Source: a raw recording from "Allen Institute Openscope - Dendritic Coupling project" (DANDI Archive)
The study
Mice expressing GCaMP6f in layer 2/3 or layer 5 pyramidal neurons watch visual sequences while two depths of visual cortex are imaged together. It asks whether coupling between apical dendrites and cell bodies depends on how well visual input matches predictions.

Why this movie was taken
It is one of many recordings, not chosen for what it shows, and may be uneventful. The awake, head-fixed female mouse 662470 (Rbp4-Cre;Camk2a-tTA;Ai93, 85 days old) was free to run on a wheel. Layer 5 pyramidal neurons in the anteromedial visual area express GCaMP6f (brighter when calcium rises with activity). Left: nominal depth 16 µm, aimed at apical dendrites. Right: 357 µm, aimed at cell bodies. A bright cell can ghost at the same spot in the other panel. Blank screen 0 to 9.8 s, then regular Gabor sequences ('fixed' block; four 0.3 s images, then 0.3 s blank, every 1.5 s) to 50.2 s, without violations. Wheel speed: 0 until 22.5 s, up to 4 cm/s at 25 to 30 s, then 0 to 1. Motion-corrected and denoised by the authors; three raw frames (9.5 Hz) averaged per frame, about 0.32 s, so brief events are blurred. Contrast is fixed separately per panel; scale not recorded.

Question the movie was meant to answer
Does activity in either plane change between blank screen and regular Gabor sequences, or with running, and do the two planes change together?

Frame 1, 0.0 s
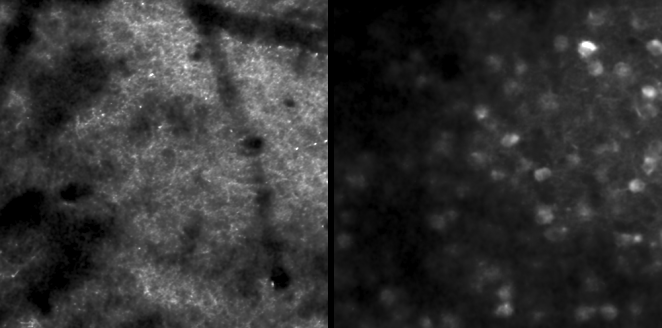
Layer 5 pyramidal neurons span the depth of cortex. Their cell bodies sit deep, in the right panel, and each can send an apical dendrite up to branch as a tuft in layer 1, the level aimed at in the left panel. From other work, inputs near the soma drive spiking, while the tuft receives feedback from higher areas; back-propagating spikes and dendritic calcium spikes can link the two. GCaMP6f reports the resulting calcium rises, so the recording can test whether tuft and soma signals shift together when the blank screen gives way to predictable Gabor sequences, or when the mouse runs.

At this moment the screen is blank and the mouse is still. The superficial plane is a dense mesh of fine processes, probably mostly tuft branches, with bright puncta that may be dendrites crossing the plane or varicosities; unlabelled blood vessels cut dark paths through it. In the deep plane, a scattered minority of somata stand out, several with dimmer centres, as expected when GCaMP stays out of the nucleus. The brightest cell, near the top of the close-up, may be spiking spontaneously or simply express more indicator; a single frame cannot separate these, nor match any dendrite to its soma.

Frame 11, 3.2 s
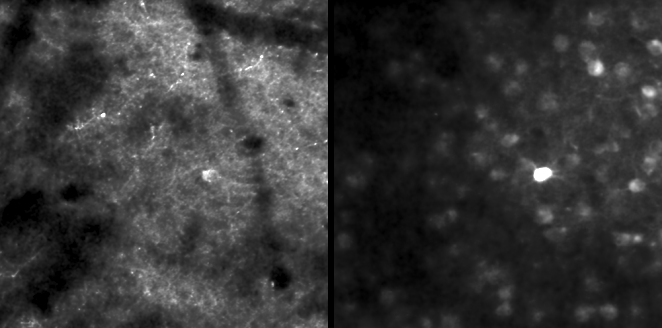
Individual layer 5 neurons are firing in turn while the screen is blank and the mouse is still, so this is ongoing activity rather than a response to Gabors or running. The soma that was brightest at the start fades within about 1.5 s, so it was mostly carrying a decaying calcium transient rather than simply expressing more indicator. Its neighbour then flares by 2.2 s and is already dimming at 3.2 s, with no obvious response in the superficial plane.

A third soma, still dim at 2.5 s, is now very bright with its proximal dendrites lit, probably after a burst of spikes. Several scattered thin segments in the superficial plane brighten in the same interval, consistent with branches of one tuft recruited by back-propagating spikes or a dendritic calcium spike. No continuous dendrite links them to that soma, and this sampling cannot tell which led. The round superficial spot matches the soma's position and is probably its ghost; the thin segments have no such deep counterpart.

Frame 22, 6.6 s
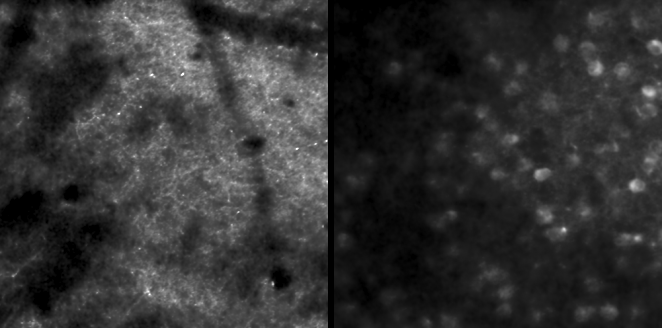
The third layer 5 neuron is now clearing its calcium, and with no sign of renewed firing the network settles back to sparse spontaneous activity. Its soma dims quickly to about 4.4 s, then slowly, and is still brighter than most neighbours at 6.6 s. The thin segments in the superficial plane have largely faded by 3.8 s, as have the soma's proximal dendrites. Thin processes have a high surface-to-volume ratio and usually extrude calcium faster than a soma, though the soma also began saturated, which exaggerates its lag. The shared onset keeps a tuft-soma link plausible but unproven. The round superficial spot dims along with the soma, supporting the ghost reading.

A more isolated soma brightens at 5.0 to 5.4 s and is nearly back to baseline by 6.6 s, probably after only a few spikes. No branch pattern like the earlier one appears above it, so either its tuft was not engaged or its branches lie outside this thin plane.

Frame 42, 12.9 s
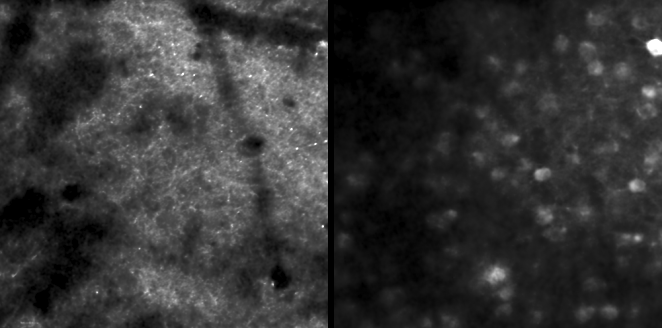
Sparse firing continues as the first Gabor sequences arrive, with no sign that the layer 5 population switches state. During the blank, one isolated soma far from the main cluster flares at 8.5 to 8.8 s and is back near baseline by 9.2 s. After Gabor onset, the central soma that burst at 3.2 s flares again, peaking at 10.4 s, midway through the first sequence, and falls to about a seventh of that peak by 12.0 s despite a second sequence. A soma at the plane's edge fires twice, at 11.7 s and more strongly at 12.3 to 12.6 s, and is still saturated at 12.9 s as another soma brightens. Different cells at different times could mean selectivity for particular images or simply continued spontaneous firing; three sequences cannot separate these.

Two small superficial segments rise with the central soma and peak at 10.7 s, about one frame after it. They are offset from it, so a simple ghost does not explain them; they may be its tuft branches or another neuron's. The superficial spot at 12.9 s does match the saturated edge soma's position and is probably its ghost. Most processes and somata stay unchanged.

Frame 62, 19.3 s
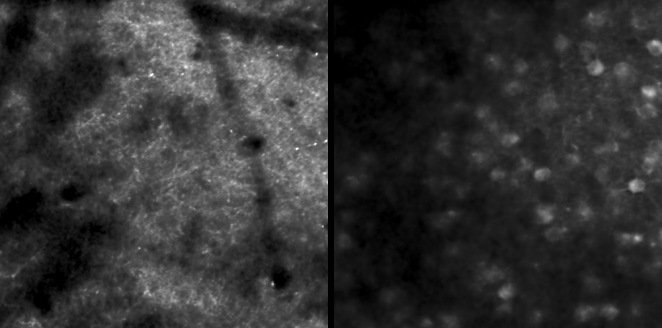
Layer 5 neurons keep firing sparsely through further Gabor sequences while the mouse stays still, and some cells now fire repeatedly. Two adjacent somata, the neighbours that fired at separate times at 0 and 2.2 s, flare together at 13.9 s. The upper is near baseline by 15.1 s, while the lower fires alone at 16.4 s and then declines. Their joint flare could reflect shared input or chance, since each also fires without the other. The lower cell's two flares fall late in one sequence and midway through another, and a second soma far from this pair peaks at 15.8 and 17.7 to 18.0 s, at the start of one sequence and early in the next. Firing locked to one image is therefore not evident.

In the superficial plane, several puncta near a vessel start to brighten by 14.2 s, one frame after the pair, peak around 14.5 to 15.1 s and fade slowly, mostly gone by 17.0 s. Their slow time course differs from the pair's quick decay, and no other deep soma flares with them, so they may belong to neurons outside the deep plane, reflect local dendritic activity or be loosely linked to the pair. The planes show no consistent coupling.

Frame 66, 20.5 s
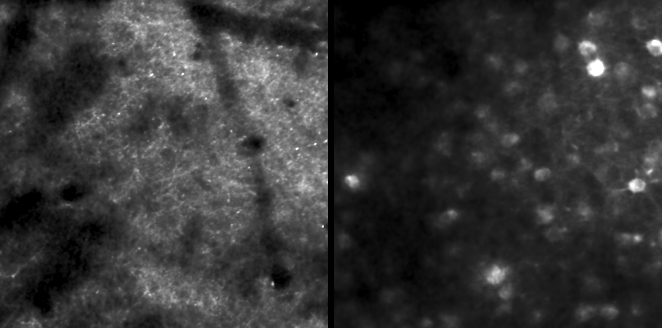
Several layer 5 neurons now fire almost together, the most synchronous episode so far, while the mouse is still stationary. Calcium is low through 19.9 s; by 20.2 s an isolated soma far from the main cluster is bright and an adjacent pair is rising. By 20.5 s the pair's lower soma is saturated, and at least three others, widely spaced, have brightened, one with its proximal dendrites lit. The pair is the one that co-fired at 13.9 s, but its members have also fired apart, at 0, 2.2 and 16.4 s, and now many cells rise with them, so a private shared input is not needed to explain this flare.

Firing starts around the blank gap or the very start of the sequence due at 20.3 s; each frame averages about 0.32 s, so the order is not resolved, though the isolated cell is already near its peak. Anticipation, a late response to the previous sequence, a fast response to the new one or rising arousal are all possible, but guesses.

Scattered small superficial puncta brighten modestly over the same frames, consistent with some tufts being engaged. They are not soma-shaped ghosts, but their parent cells cannot be identified, and most somata and superficial processes barely change.

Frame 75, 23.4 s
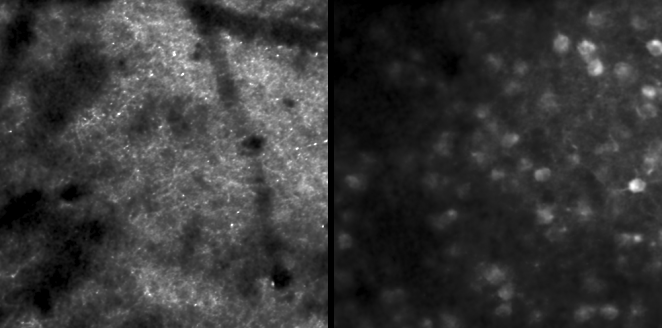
The synchronous episode breaks up as layer 5 cells stop firing at different times, and about a second after running begins both planes brighten together, diffusely. The cell with lit proximal dendrites peaks late: at 20.8 s its soma saturates and its dendrites stand out, probably after a burst, when an edge soma also peaks while most other participants are already dimming. Its calcium then falls until 23.4 s without a visible second rise. The superficial spot at 20.8 s matches this soma and is probably its ghost. Only small rises are seen at 22.1 to 22.4 s despite the sequence due at 21.8 s, which argues against a reliable population response to each sequence.

At 23.4 s the background away from individual cells rises by roughly 6% superficially and 13% in the deep plane, as the upper cell of the pair and a neighbour brighten. This fits a shared rise in neuropil activity, perhaps with arousal, but a new sequence was due at 23.3 s and similar smaller co-fluctuations occurred while the mouse was still. Superficial puncta beyond the main vessel have become slowly more numerous since about 20 s, before running, so movement alone does not explain them; a slight focus shift may contribute.

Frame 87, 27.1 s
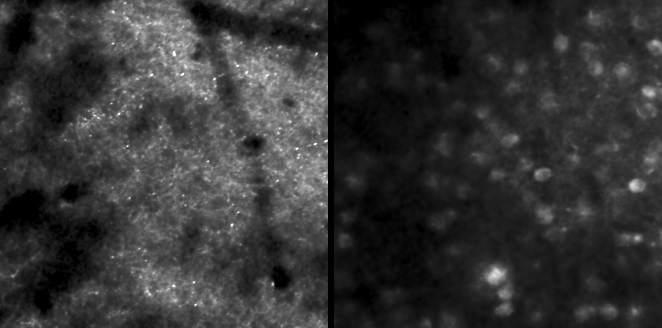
Layer 5 cells go on firing in small, shifting groups as running picks up, and the diffuse brightening of 23.4 s does not last: it peaks by 23.7 s and is almost gone by 25.2 s in both planes. At 24.0 s three widely spaced somata brighten together, one strongly, while the pair's upper cell is already dimming. Two of the three are near baseline by 24.6 s, suggesting few spikes.

The strongest belongs to a column of three adjacent somata. Its lower neighbour flares at 24.6 s and the upper one only at 27.1 s, so these neighbours fire in turn and are probably not driven by one shared input. The 24.0 and 27.1 s flares fall at a similar sequence phase but in different cells, which gives no sign of reliable image locking. Somata are relatively quiet around 25.2 s, then at 25.9 to 26.2 s a distant cell develops an intense small central spot, probably a soma or an apical dendrite rising through the plane.

Superficially, a row of puncta across the main vessel lights up at 24.0 to 24.3 s, probably one dendrite, and fades by 24.9 s. Since the background falls as speed rises, movement does not steadily raise dendritic activity. The column's flares have no clear superficial partner.

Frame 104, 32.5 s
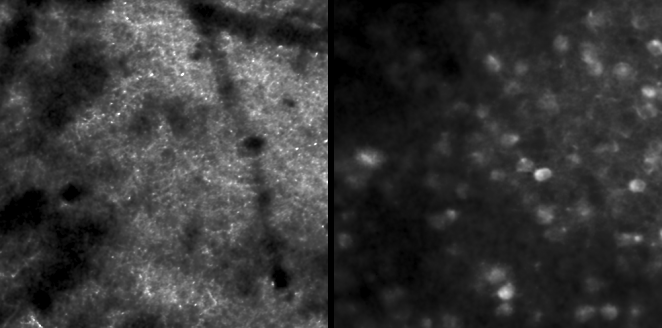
Layer 5 cells keep taking turns as running peaks and ends. At 28.1 to 28.4 s, near the highest running speed, thin superficial branches brighten at two separate margins of the plane, the clearest dendritic event of the running bout. A deep cell group far from the column flares at 28.4 s, but the shared timing alone cannot make it the parent. The column again fires mostly in sequence: as its upper soma dims, the lower peaks at 28.1 s and, after a further flare of the upper at 30.0 s, the middle saturates at 30.6 s, which further weakens a single shared drive. A central soma is bright by 29.0 s, peaks at 29.4 s and remains slightly elevated to 32.5 s. It spans a blank gap and the next sequence, so the flare probably reflects a burst or repeated spiking rather than a brief response to one image.

By 32.5 s, with running nearly over, several widely spaced somata brighten modestly and the background begins to rise in both planes. Shared input, the sequence due at 32.3 s or chance could explain this.

Superficially, a thin segment brightens at 30.6 s, and a branched process at the plane's edge stands out at 32.5 s. These are probably tuft dendrites without an identifiable parent. During the fast part of the run neither plane brightens as a whole, so running does not visibly raise tuft and soma activity together.

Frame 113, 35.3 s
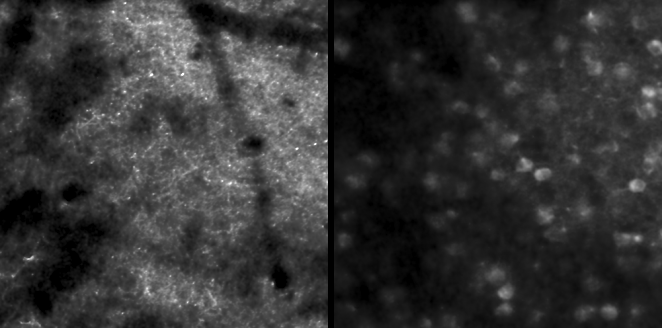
Thin dendritic branches in the superficial plane now light up one after another, making this the clearest run of dendritic events so far, with running essentially over. The edge process from 32.5 s fades as a forked branch elsewhere flares at 32.8 to 33.1 s. Both planes also brighten diffusely, by roughly 6% superficially and 12% deep, and several somata flare at 32.8 to 33.1 s, so the fork is not an isolated event, though any parent is unidentified. The fork is weaker by 33.5 s and nearly gone by 34.1 s. Back-propagating spikes or a dendritic calcium spike could produce it.

At 33.8 s, as the next sequence is due, scattered superficial puncta and segments flare together with several small intense deep spots, probably apical trunks crossing the plane, and with the lowest cell of a column of three. This is the densest two-plane event so far. A central soma then saturates at 34.1 to 34.4 s and a distant one at 34.4 s, while two further superficial segments brighten at 34.4 and 34.7 s. Their shapes and positions argue against ghosting, so tuft-soma coupling is possible, but timing alone cannot pair them. By 35.3 s most of these signals and the diffuse brightening have fallen, with no sustained shift in either plane.

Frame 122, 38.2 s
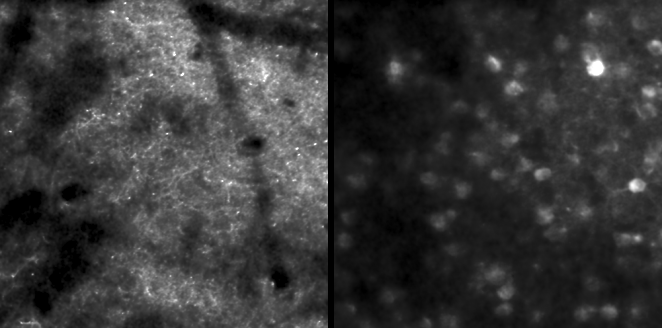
Layer 5 dendrites now fire clearly without a visible somatic partner. At 36.0 to 36.3 s, midway to late in a sequence, a long thin superficial branch lights up along its length together with several scattered segments, while the deep somata stay quiet. The long branch has largely faded by 36.6 s. In V1 layer 5 neurons followed from tuft to soma, only 1.4% of tuft events lacked a somatic event [PMC6974354], so the parent somata more likely lie outside this deep plane than stayed silent. The scattered segments could belong to one tuft or several.

A distant soma is already bright at 36.9 s, as the next sequence starts, and saturates at 37.2 s with its proximal dendrite lit; a bent superficial branch flares only from 37.2 s, holds to 37.6 s and fades by 37.9 s. That soma could be its parent, but a different deep cell group rises with the branch over the same frames. The diffuse superficial spot matching the soma's position is probably its ghost. At 37.6 s another soma saturates as further superficial segments brighten for about two frames, a second close match. By contrast, the soma that saturates at 38.2 s has no comparable branch, only a spot at its own position. The planes show episodic coincidence rather than a steady shared state.

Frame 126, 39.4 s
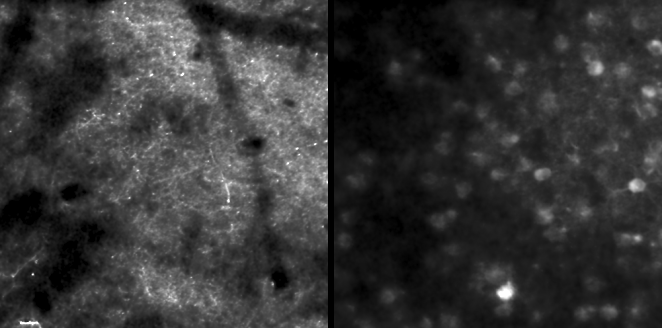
The layer 5 neurons hand over activity again: the previous group clears its calcium while a different cell fires late in the sequence that began near 38.3 s. The soma saturated at 38.2 s stays bright through 38.5 s, then fades steadily to 39.4 s with no renewed rise, and several modestly active neighbours also dim. A soma far from it brightens abruptly at 39.1 s and saturates by 39.4 s, consistent with a burst still adding calcium.

In the superficial plane, the edge process brightens again from about 38.8 s, before that soma's clear rise, while a separate thin branch lights up along its length only at 39.4 s. Neither lies at the soma's position or has its shape, so ghosting is unlikely. The later branch could be the firing cell's tuft invaded by back-propagating spikes, but a chance overlap fits equally well. The earlier edge event suggests at least two dendritic sources. Most of both planes stays unchanged, so coincidence remains local.

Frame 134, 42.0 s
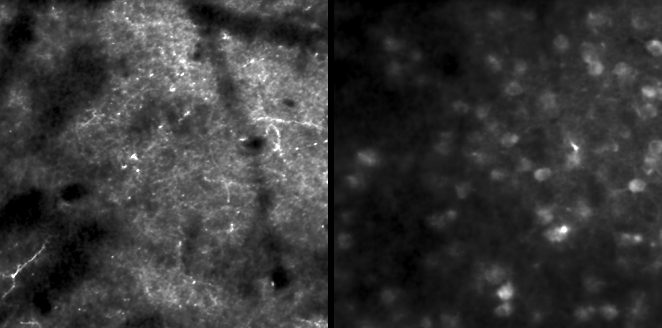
Layer 5 dendrites and somata now become active together in the most coordinated two-plane episode so far. The thin branch that lit up at 39.4 s peaks at 39.8 s, while the saturated soma is already dimming, and is mostly gone by 40.4 s. That mismatch weakens the earlier suggestion that back-propagating spikes from that soma drove it. At 40.4 s a short superficial segment and a displaced soma brighten briefly, and after a lull at 40.7 s one soma flares alone at 41.0 to 41.3 s with no large branch to match.

At 42.0 s, midway through the sequence begun near 41.3 s, a long branch, a hooked branch, a forked process at the plane's edge and scattered puncta all flare superficially. In the deep plane, two somata brighten with intense spots attached, probably proximal dendrites or apical trunks, and a third, distant soma brightens modestly. The branch shapes argue against ghosting, and their wide separation suggests several tufts. Shared input, image response or arousal could recruit them, but earlier sequences brought no event this widespread, and parentage and order remain unresolved.

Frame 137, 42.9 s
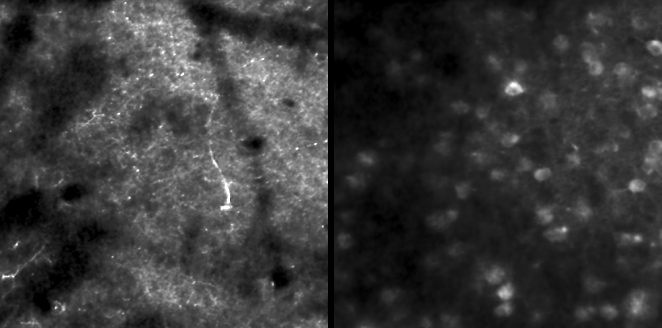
The coordinated episode subsides over about half a second, and a different layer 5 cell and dendrite take over. The long and hooked superficial branches weaken by 42.3 s and are largely gone by 42.6 s, while the forked edge process peaks only at 42.3 s, so the branches do not share one time course and probably belong to more than one neuron. Of the two somata with attached spots, one is already dimming at 42.3 s and the other still at its peak; both fall afterwards. The column of three briefly brightens at 42.3 s in its other members, then eases.

At 42.6 s, around the blank gap, a previously dim soma flares with its nucleus still dark, and a long superficial branch lights up with it. Both are brighter at 42.9 s. This looks like a close tuft-soma match in timing, but the branch is the same one that lit up at 39.4 to 40.1 s, when this soma stayed silent, and a smaller flare of the soma at 38.2 s came without it. They are therefore unlikely to be a fixed pair; another, unseen neuron may own the branch. The branch is brightest and thickest toward one end, perhaps where a trunk enters the plane and divides. Onset near the gap argues against the new sequence as the trigger.

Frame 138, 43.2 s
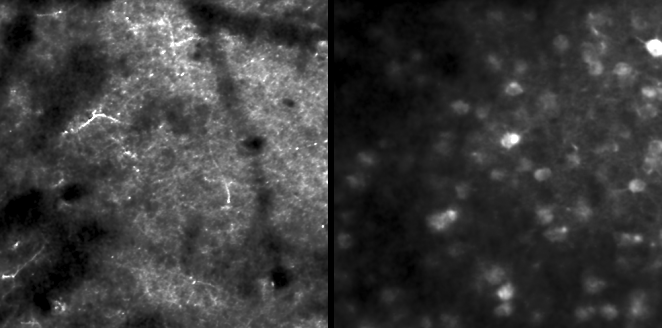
Layer 5 cells pass activity on again, and a second, larger two-plane episode begins barely a second after the one at 42.0 s. The soma that flared at 42.6 s dims sharply by 43.2 s, and the long superficial branch fades with it, its thin stretch almost vanishing while the thicker end persists. They rise and fall together this time, but the same branch lit up at 39.8 s without that soma, so one episode does not make them one neuron.

Meanwhile a soma that was dim at 42.9 s saturates with a proximal dendrite lit, probably after a burst. A second soma with an intense attached spot, perhaps its apical trunk, also flares, and a more distant cell group brightens. Superficially, a bent branch, a forked process and several separate segments light up, probably in more than one tuft. The bent branch is the one that fired at 37.2 to 37.6 s, and the distant cell group rose then too, whereas the soma saturated at that time is quiet now. That makes the cell group the better candidate partner, although it flared at 28.4 s without the branch. In V1, about 40% of somatic events fail to reach the distal tuft [PMC6974354], so such a miss does not exclude coupling.

The background also rises in both planes, by about a tenth superficially and more in the deep plane, the largest diffuse shift so far. This falls early in the sequence begun near 42.8 s, whereas the 42.0 s episode came midway, so locking to one image is not evident. Shared input or arousal remains a guess.

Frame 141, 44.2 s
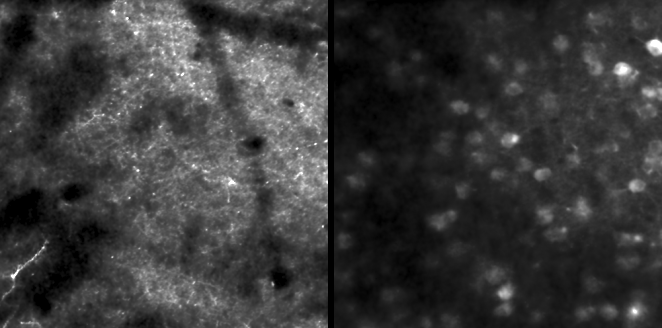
The second two-plane episode breaks up as layer 5 cells clear their calcium at different rates, and another dendrite-soma coincidence follows about a second later. The bent branch persists to 43.6 s, then fades. The forked process is already weak by then. The soma with the attached spot dims gradually from 43.6 s, while the saturated one stays bright to 44.2 s, with its nucleus reappearing, so it probably fired the largest burst. The diffuse brightening lingers in both planes to 44.2 s.

A second soma beside the saturated one jumps from dim to saturated at 43.6 s, then declines with no new long branch to match, so strong somatic firing need not have a visible tuft partner in this thin plane.

At 44.2 s, around the blank gap, a branched process at the superficial plane's edge lights up along its length as a distant deep cell develops an intense central spot, perhaps its soma or a trunk rising through the plane. Shape and position exclude ghosting. But the same process fired at 42.0 to 42.3 s without this cell, and the cell fired at 25.9 to 26.2 s without the process, so chance or common input explains the match better than one neuron.

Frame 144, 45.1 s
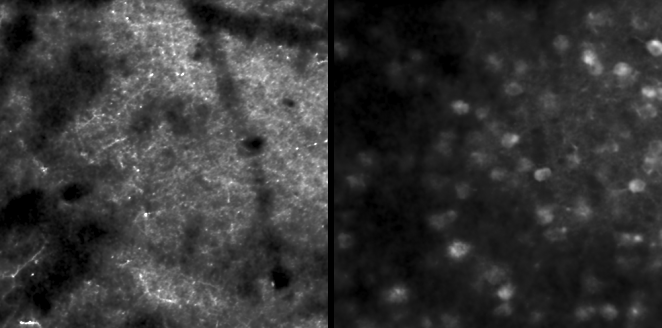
Another chain of local activity runs through both planes early in the sequence begun near 44.3 s. The branched edge process and the deep cell with the intense spot both stay bright to 44.5 s and fall sharply by 44.8 s. Their shared decay would fit coupling, but they lie almost a field width apart and have each fired earlier without the other, so common input to two neurons, or chance, is more plausible than one cell. A short segment at the plane's edge stays bright to 45.1 s, suggesting a separate dendritic source.

At 44.8 s several scattered superficial segments flare together and then fade, possibly one tuft crossing the plane in pieces. One soma has been bright since 44.5 s, and another jumps up in the same frame as the segments and remains bright at 45.1 s, which makes it the closer match in timing; a single event cannot confirm parentage. By 45.1 s a curved branch and a bright punctum light up elsewhere as two further somata rise. Their shapes and positions argue against ghosting. Activity passes between subsets while the diffuse brightening that began near 43 s drains from both planes.

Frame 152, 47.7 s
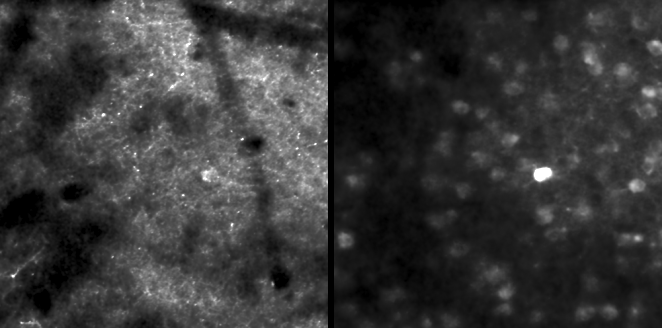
The layer 5 population falls quiet, several cells fire modestly, and then a single cell fires a strong burst. The two somata rising at 45.1 s are already dimming by 45.4 s and near baseline by 46.1 s, and the curved superficial branch is gone by then too. The diffuse brightening of the preceding seconds has also ended by 45.4 s. Both planes stay quiet through 46.4 s even though a sequence began near 45.8 s, which again argues against a reliable population response to each one.

At 46.7 s a small spot beside one soma flares for about one frame, probably a dendrite or apical trunk. At 46.7 to 47.0 s, late in the sequence, a few widely spaced somata and a second small deep spot brighten modestly with superficial puncta, and the background rises slightly in both planes. A central soma rises at 47.3 s and by 47.7 s is saturated, with thin proximal dendrites lit, while two other somata begin to brighten. This falls around the start of the next sequence, but one cell's timing does not show image locking.

The round superficial patch at 47.7 s matches the saturated soma's position and is probably its ghost. A short segment and a few puncta lie elsewhere and brighten too, so they could be tuft branches, with no identifiable parent.

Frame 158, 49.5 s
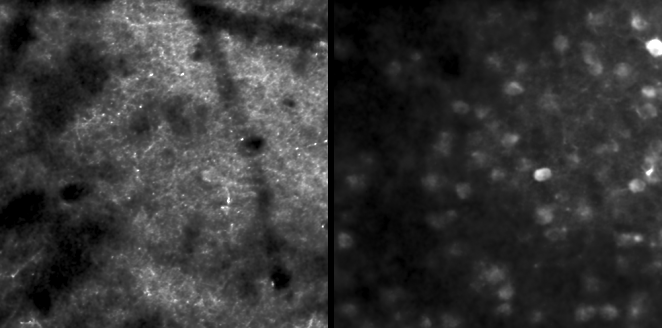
Layer 5 cells and dendrites go on activating in short-lived subsets while the central neuron slowly clears its burst. Its soma is still saturated at 48.0 s, with proximal dendrites lit, then declines steadily to 49.5 s. The round superficial patch fades with it, supporting the ghost reading.

Midway through the sequence begun near 47.3 s, a long thin superficial branch lights up at 48.0 s, peaks at 48.3 s and is faint by 48.9 s. Two well-separated somata flare strongly at 48.0 s, with a weaker rise in one of the column, and two more brighten at 48.3 s. Any of them could be the parent, or none.

Early in the next sequence, an intense deep spot, probably a dendrite or trunk, and a branch at the superficial plane's edge brighten together at 48.9 to 49.2 s, then weaken. A different branch lights up mainly at 49.2 s. The soma that matched the long branch at 42.9 s saturates again at 48.9 s, yet that branch shows only a weak signal then, and its lower end flares at 49.5 s, when the soma is already fading. This lag and the branch's earlier flare without the soma argue against a simple pairing. By 49.5 s an edge soma also saturates. Coupling again looks local.

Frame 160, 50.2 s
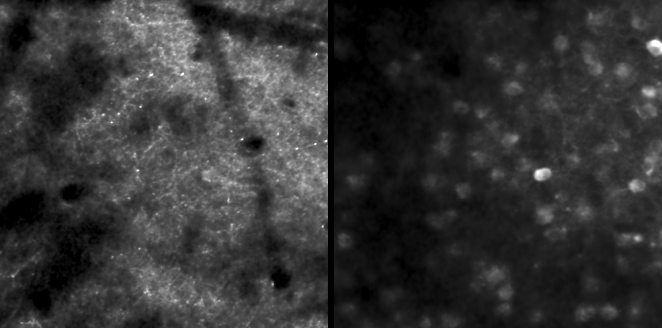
The recording ends with layer 5 cells and dendrites clearing calcium through the late part of the sequence and into the blank gap, with no clear new event in either plane. The short superficial segment that flared at 49.5 s is weaker by 49.9 s and nearly gone by 50.2 s, and the branch at the plane's edge fades too. The intense deep spot also falls, as expected for a thin dendrite or trunk. The edge soma dims more slowly at first, and its darker centre reappears as it leaves saturation. The central soma barely declines further, so it may be in a slow tail or still firing a little.

Overall, the change from blank to Gabors brings no visible shift in either plane, and running brings only a brief shared brightening near its start, no larger than others seen with the mouse nearly still. Sparse subsets fire throughout. The background of the two planes rises and falls together, most strongly around 43 s. Joint tuft-soma episodes look more frequent after about 32 s, especially from 42 s, when the mouse is nearly still, but branches recur with different somata, and one mouse without traced dendrites cannot establish a cause or true coupling.

